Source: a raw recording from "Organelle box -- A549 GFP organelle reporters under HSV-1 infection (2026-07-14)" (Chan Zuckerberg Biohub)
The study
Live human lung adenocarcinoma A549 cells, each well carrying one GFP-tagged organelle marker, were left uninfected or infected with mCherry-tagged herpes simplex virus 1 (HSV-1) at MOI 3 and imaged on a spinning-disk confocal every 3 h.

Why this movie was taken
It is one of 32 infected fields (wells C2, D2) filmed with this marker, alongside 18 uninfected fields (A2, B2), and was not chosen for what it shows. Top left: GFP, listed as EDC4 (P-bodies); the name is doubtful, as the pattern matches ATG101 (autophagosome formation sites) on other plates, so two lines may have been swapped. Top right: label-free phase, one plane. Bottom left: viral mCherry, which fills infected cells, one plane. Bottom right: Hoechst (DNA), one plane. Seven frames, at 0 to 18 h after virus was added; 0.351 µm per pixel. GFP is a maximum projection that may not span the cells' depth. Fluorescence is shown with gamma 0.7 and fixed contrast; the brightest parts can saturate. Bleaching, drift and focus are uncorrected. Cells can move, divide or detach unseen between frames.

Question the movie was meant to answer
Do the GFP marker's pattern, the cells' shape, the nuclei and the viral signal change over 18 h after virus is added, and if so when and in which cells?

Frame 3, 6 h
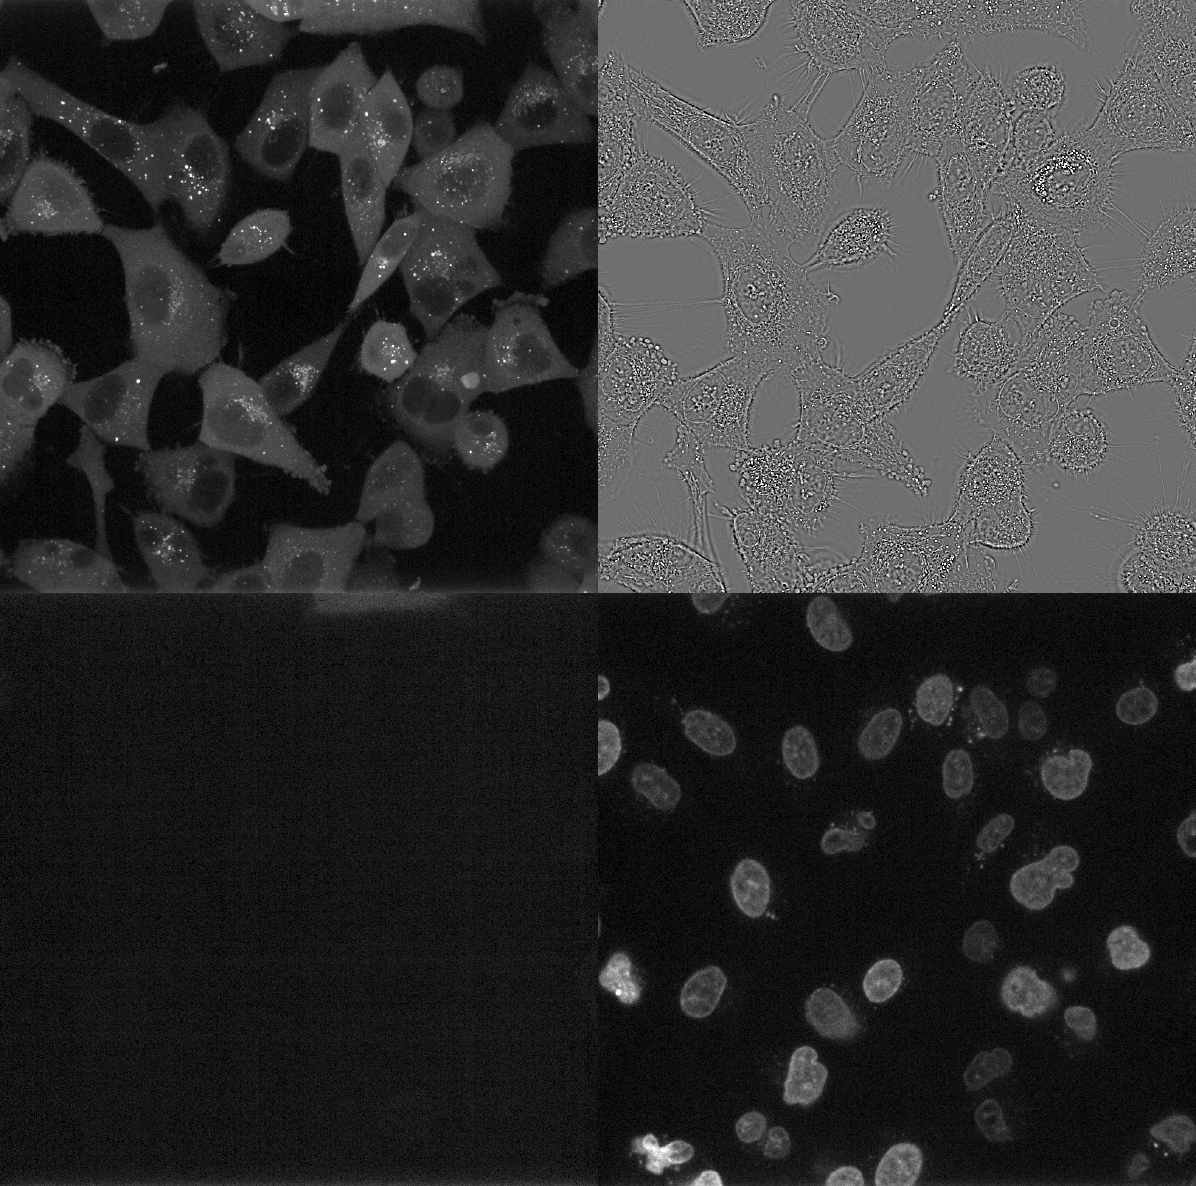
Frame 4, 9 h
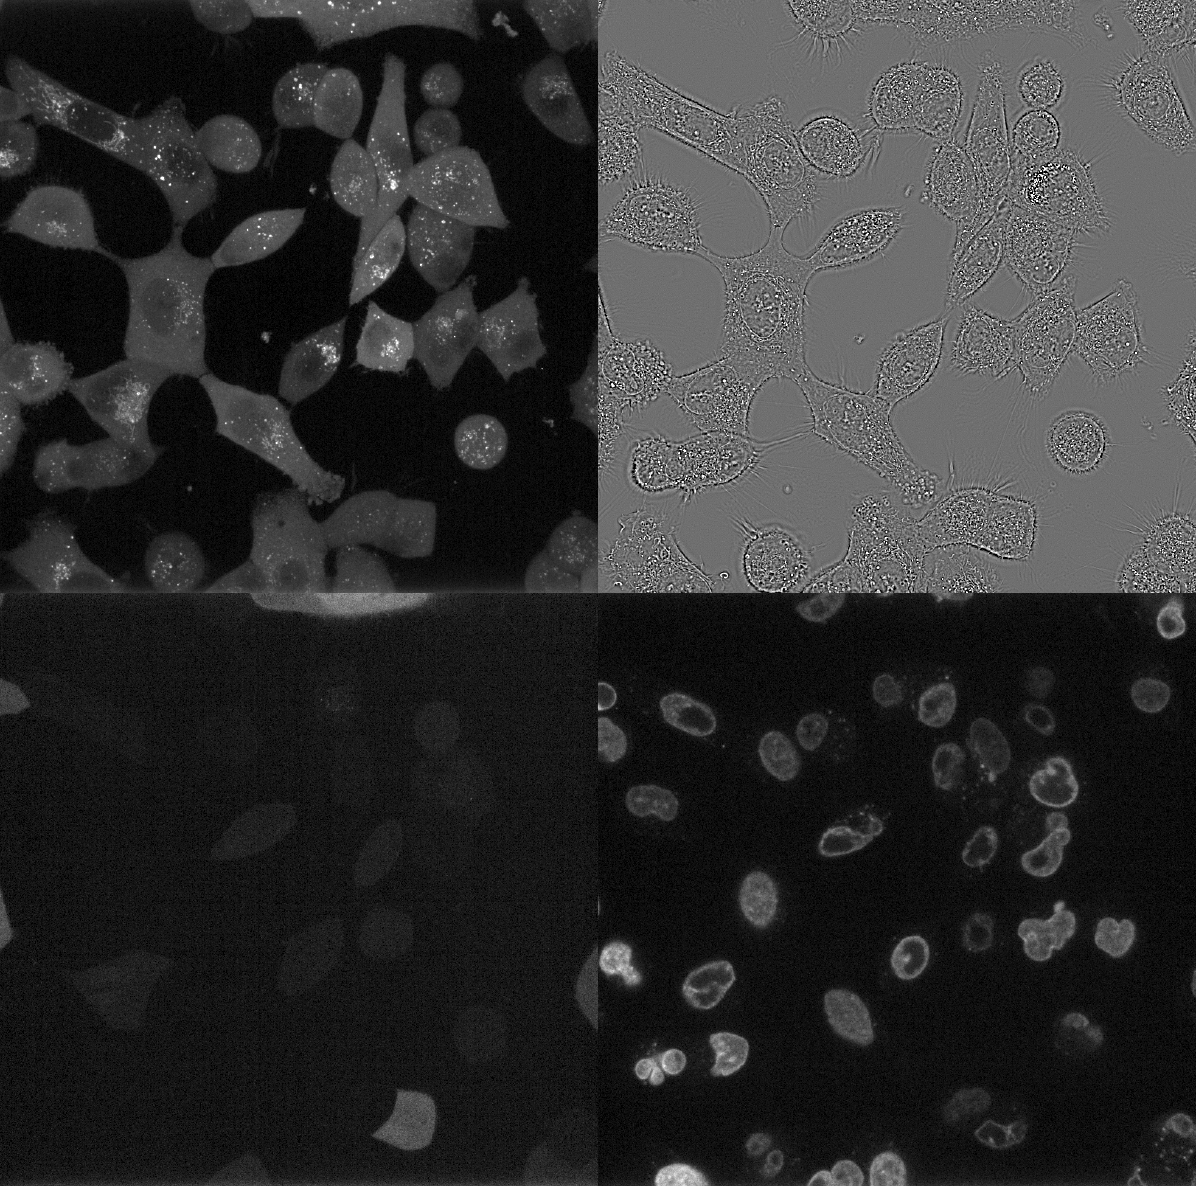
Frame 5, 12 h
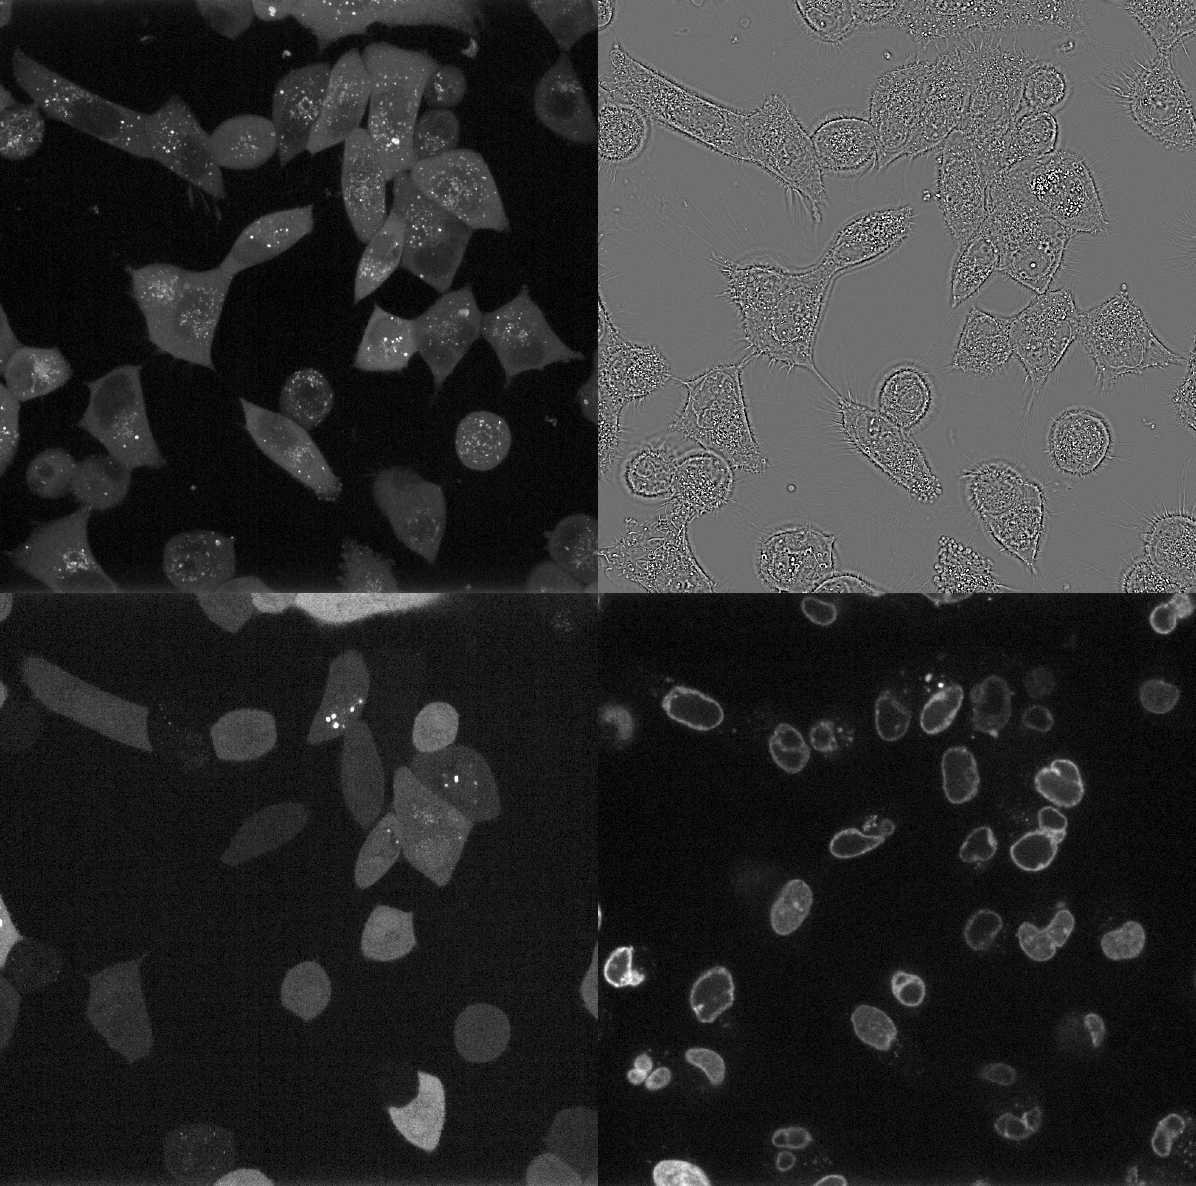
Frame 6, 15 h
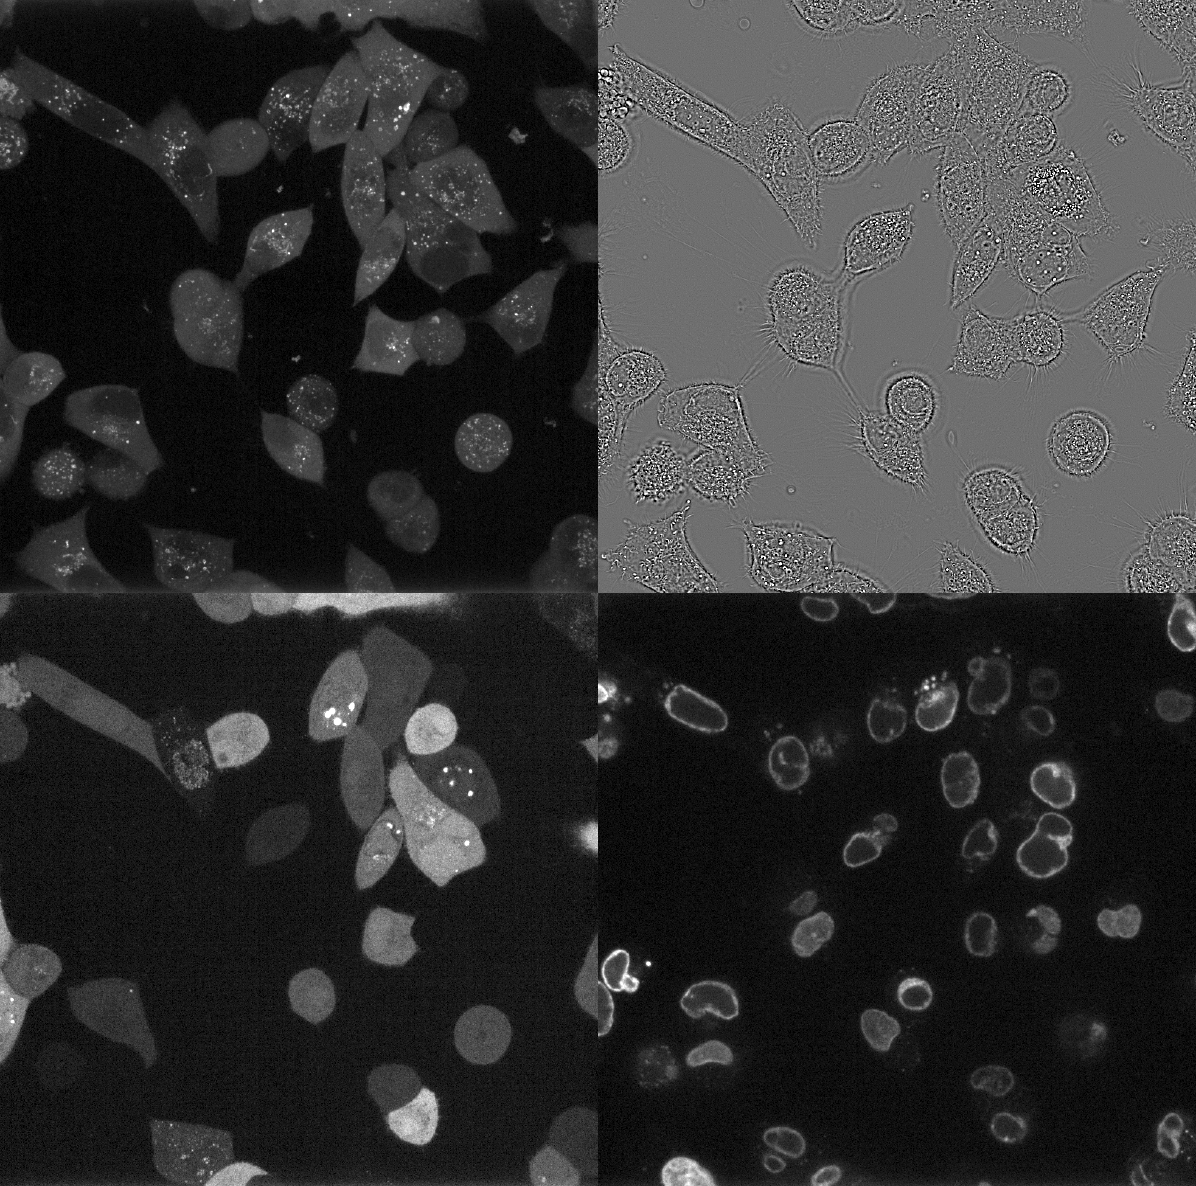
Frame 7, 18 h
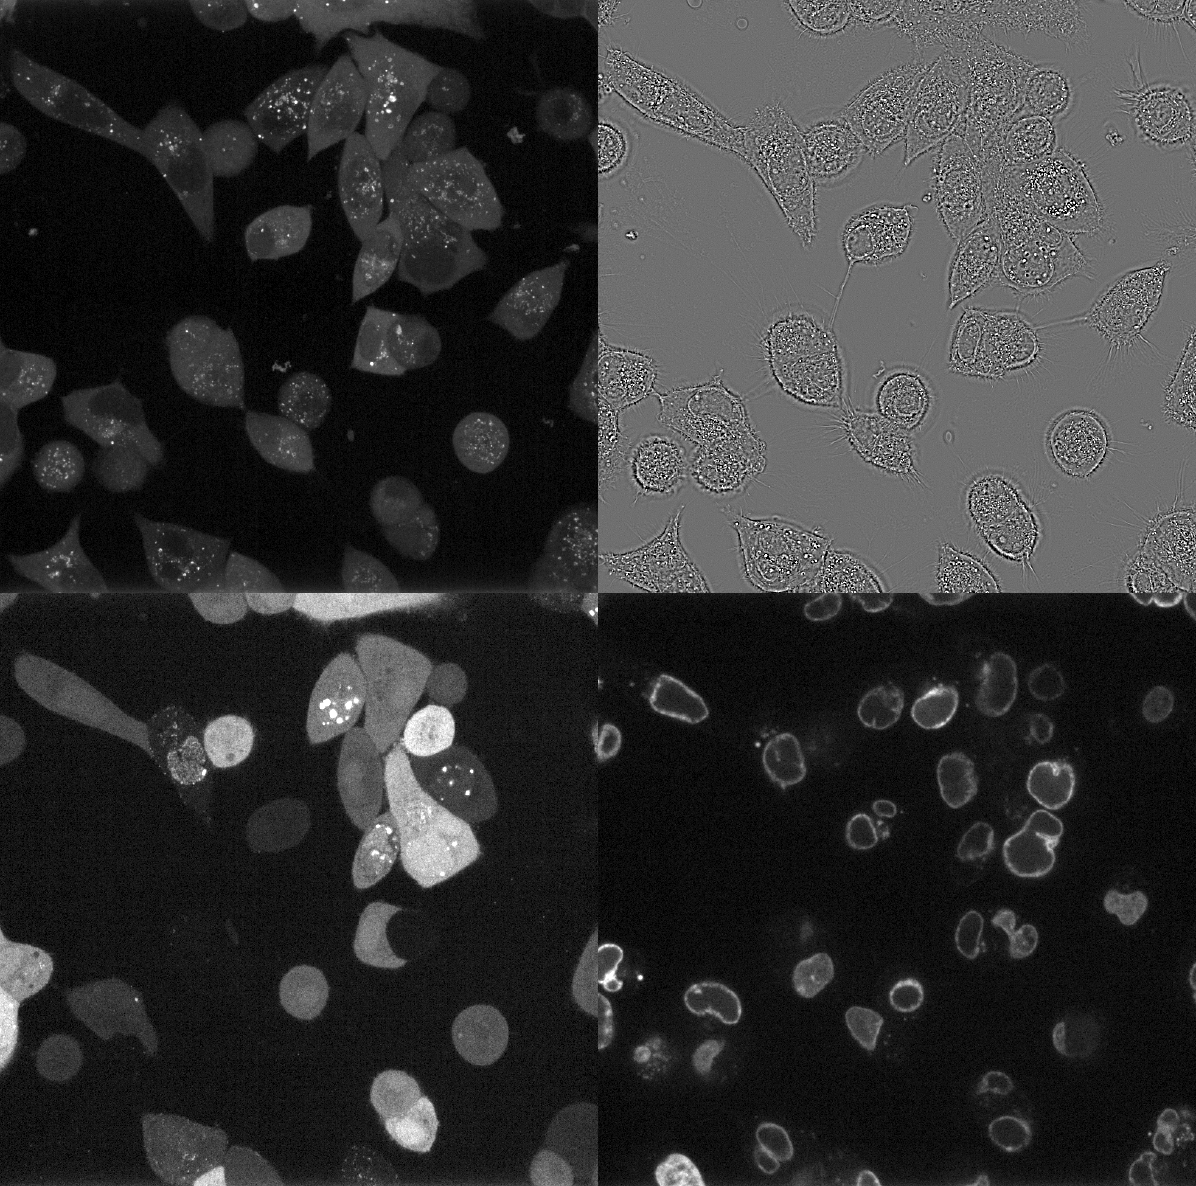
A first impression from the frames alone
One infected cell holds mCherry as grains that fill its rimmed nucleus, with little diffuse signal. Seen: at 12 h this cell has a Hoechst rim and only faint mCherry grains. At 15 and 18 h the grains pack the nuclear interior, with fewer in the cytoplasm, while diffuse signal stays low. Positive neighbours are filled evenly, and other cells with spots also have strong diffuse signal. Inference: viral protein is sorted or aggregated differently here. Nuclear assembly or replication compartments retaining the tagged product, aggregation under stress, or a variant genome giving a misfolded or fused reporter are possible. The field shows only one such cell.

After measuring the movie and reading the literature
Grains in infected nucleus resemble new virus capsids
In one herpes-infected lung cell the red viral label appears as tiny grains filling the nucleus with little even signal around them; less extreme grainy cells occur in every infected movie checked and look like published images of tagged virus shells, but what protein carries the label, and so what the grains are, is untested.

The tests that would decide this could not be run: nobody recorded which viral protein carries mCherry, and there is no capsid stain or z-stack. What follows separates what is seen from what is inferred.

Seen. When herpes simplex virus multiplies it clears the centre of the nucleus and pushes host DNA to the rim. The cell in question is negative at 9 h, shows faint grains in its cleared nucleus at 12 h, and at 15 and 18 h the grains fill the interior, with some in the cytoplasm. Its nuclear signal reaches 117 and then 196, its cytoplasmic signal 38 and then 63, with 33 spots at both times, the most in its field. Diffuse signal is low rather than absent.

How common. At the last frame of four infected fields (two wells), 13 of 102 mCherry-positive nuclei have 8 or more spots, 23 have fewer and 66 have none; in two uninfected fields 0 of 311 nucleus-frames do. Grainy nuclei therefore belong to infection and recur in all four fields. The combination of many grains with little diffuse signal is much rarer: only this cell, 1 of 102, has a nucleus/cytoplasm ratio of 2 or more. A cell in well D2 is nearest, with 38 spots and a ratio of 1.7.

Inferred. The pattern fits fluorescent VP26, a small capsid protein. In PMC3432071 HSV-1 nuclei were sorted as single, 'grainy' (many capsids filling the nucleus) and 'aggregate', and VP26 puncta have been matched to virus particles. The first reader's option of nuclear assembly is favoured, at about 65%; stress or a misfolded reporter in one cell is not.

Against. Two thirds of positive nuclei (66 of 102) show no resolved spots, which a capsid tag alone does not predict, although bright diffuse signal can hide grains. Grains avoid host chromatin clearly at 12 h in this cell but not at 18 h, and only 20 of 43 grainy nucleus-frames pass that test; evenly filled nuclei also avoid it, so it does not identify capsids. The cytoplasmic colocalisation test was too insensitive to use.

Rivals. A virus making two reporter forms, or a mixed stock, would explain the independent diffuse signal; both reporter kinds exist and herpesvirus transgenes recombine. A tagged non-capsid protein is possible. Debris and bleed-through are unlikely given the uninfected counts. Projection cannot have made the grains, since mCherry is one plane, but one plane cannot show depth.

What remains new is one extreme cell of unknown cause. Its practical value is a warning that mCherry here is not simply a cell-filling infection marker; the construct map should be checked first.

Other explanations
1. Two reporter forms, cell-filling mCherry plus mCherry on a capsid protein, from one virus, a mixed stock or recombination. For: grains and diffuse signal vary separately; 66 of 102 positive nuclei lack spots; VP26-mRFP in nuclei versus a cell-filling reporter in pseudorabies co-infection (PMC3116869, abstract); herpesvirus transgenes recombine (PMC4664988). Against: no stock information. About 35%; it overlaps with the capsid explanation, since it concerns only the diffuse part.
2. Tagged non-capsid viral protein in replication compartments. For: same place; chromatin avoidance is shared by even signal. Against: discrete grains in cytoplasm and at the cell edge. About 20%.
3. Stress aggregation or misfolded reporter in one cell. For: the extreme ratio is 1 of 102. Against: grainy nuclei in 4 of 4 infected fields; the cell stays spread to 18 h. About 10%.
4. Debris, autofluorescence or bleed-through. Against: 0 of 311 uninfected nucleus-frames; grains follow the nuclear outline at 15 and 18 h; no positive nuclear correlation with GFP (-0.11) or Hoechst (-0.16), where adding 20% of either channel would raise r to 0.14 and 0.05. In cytoplasm this test is weak: adding 10% GFP moves r only from 0.14 to 0.19. About 5%. One plane cannot exclude grains just above or below the nucleus.

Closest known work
Nearest: PMC3432071 (opened, passages and Results). HSV-1 with fluorescent VP26, or wild type stained for VP26: 'grainy' nuclei full of capsids and 'aggregate' nuclei, scored over 4-12 h, with cytoplasmic capsids. Its text indicates Fig. 3 and 4A show the patterns (figures not viewed). Same: fine grains filling nuclei, cytoplasmic grains, large foci. Differs: Vero and other cells, fixed, known construct; no low-diffuse subgroup in the passages read. Left as new: only the 1 of 102 extreme ratio in live A549 cells, cause unknown.
PMC12716837 (opened, passages): eYFP-VP26 puncta correlated with nuclear, cytoplasmic and extracellular particles in U2OS at 16 h.
PMC11915863 (opened, passages): HSV-1 with mCherry-VP26, and another strain with mCherry alone.
PMC4664988 (opened, passages): review; VP26 tagging is the commonest capsid label; transgenes recombine.
PMC3116869 (abstract only): VP26-mRFP in nuclei versus cell-filling reporter, pseudorabies.
PMC5473834, PMC6832731 (abstracts only): chromatin at the nuclear edge and capsid movement.

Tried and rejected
A first spot count with one fixed threshold scored bright, evenly filled cells as grainy from shot noise; replaced by a brightness-matched threshold. Automatic nuclei miss or split some cells and include fragments, so 13 of 102 guides ranking and is not a prevalence. Chromatin avoidance as proof of capsids was rejected: 23 of 43 grainy nucleus-frames fail it and even signal shows it too. GFP colocalisation in cytoplasm gave r near 0 or 0.14 (another mask); the synthetic control shows little sensitivity, and GFP is a projection whereas mCherry is one plane, so no conclusion is drawn. Raw-data handling: mCherry is one plane, so projection did not create the grains; gamma and saturation affect brightness of large foci, not the target's fine grains; downsizing limits grain size; 3 h sampling hides order and motion; focus may change apparent grain number.

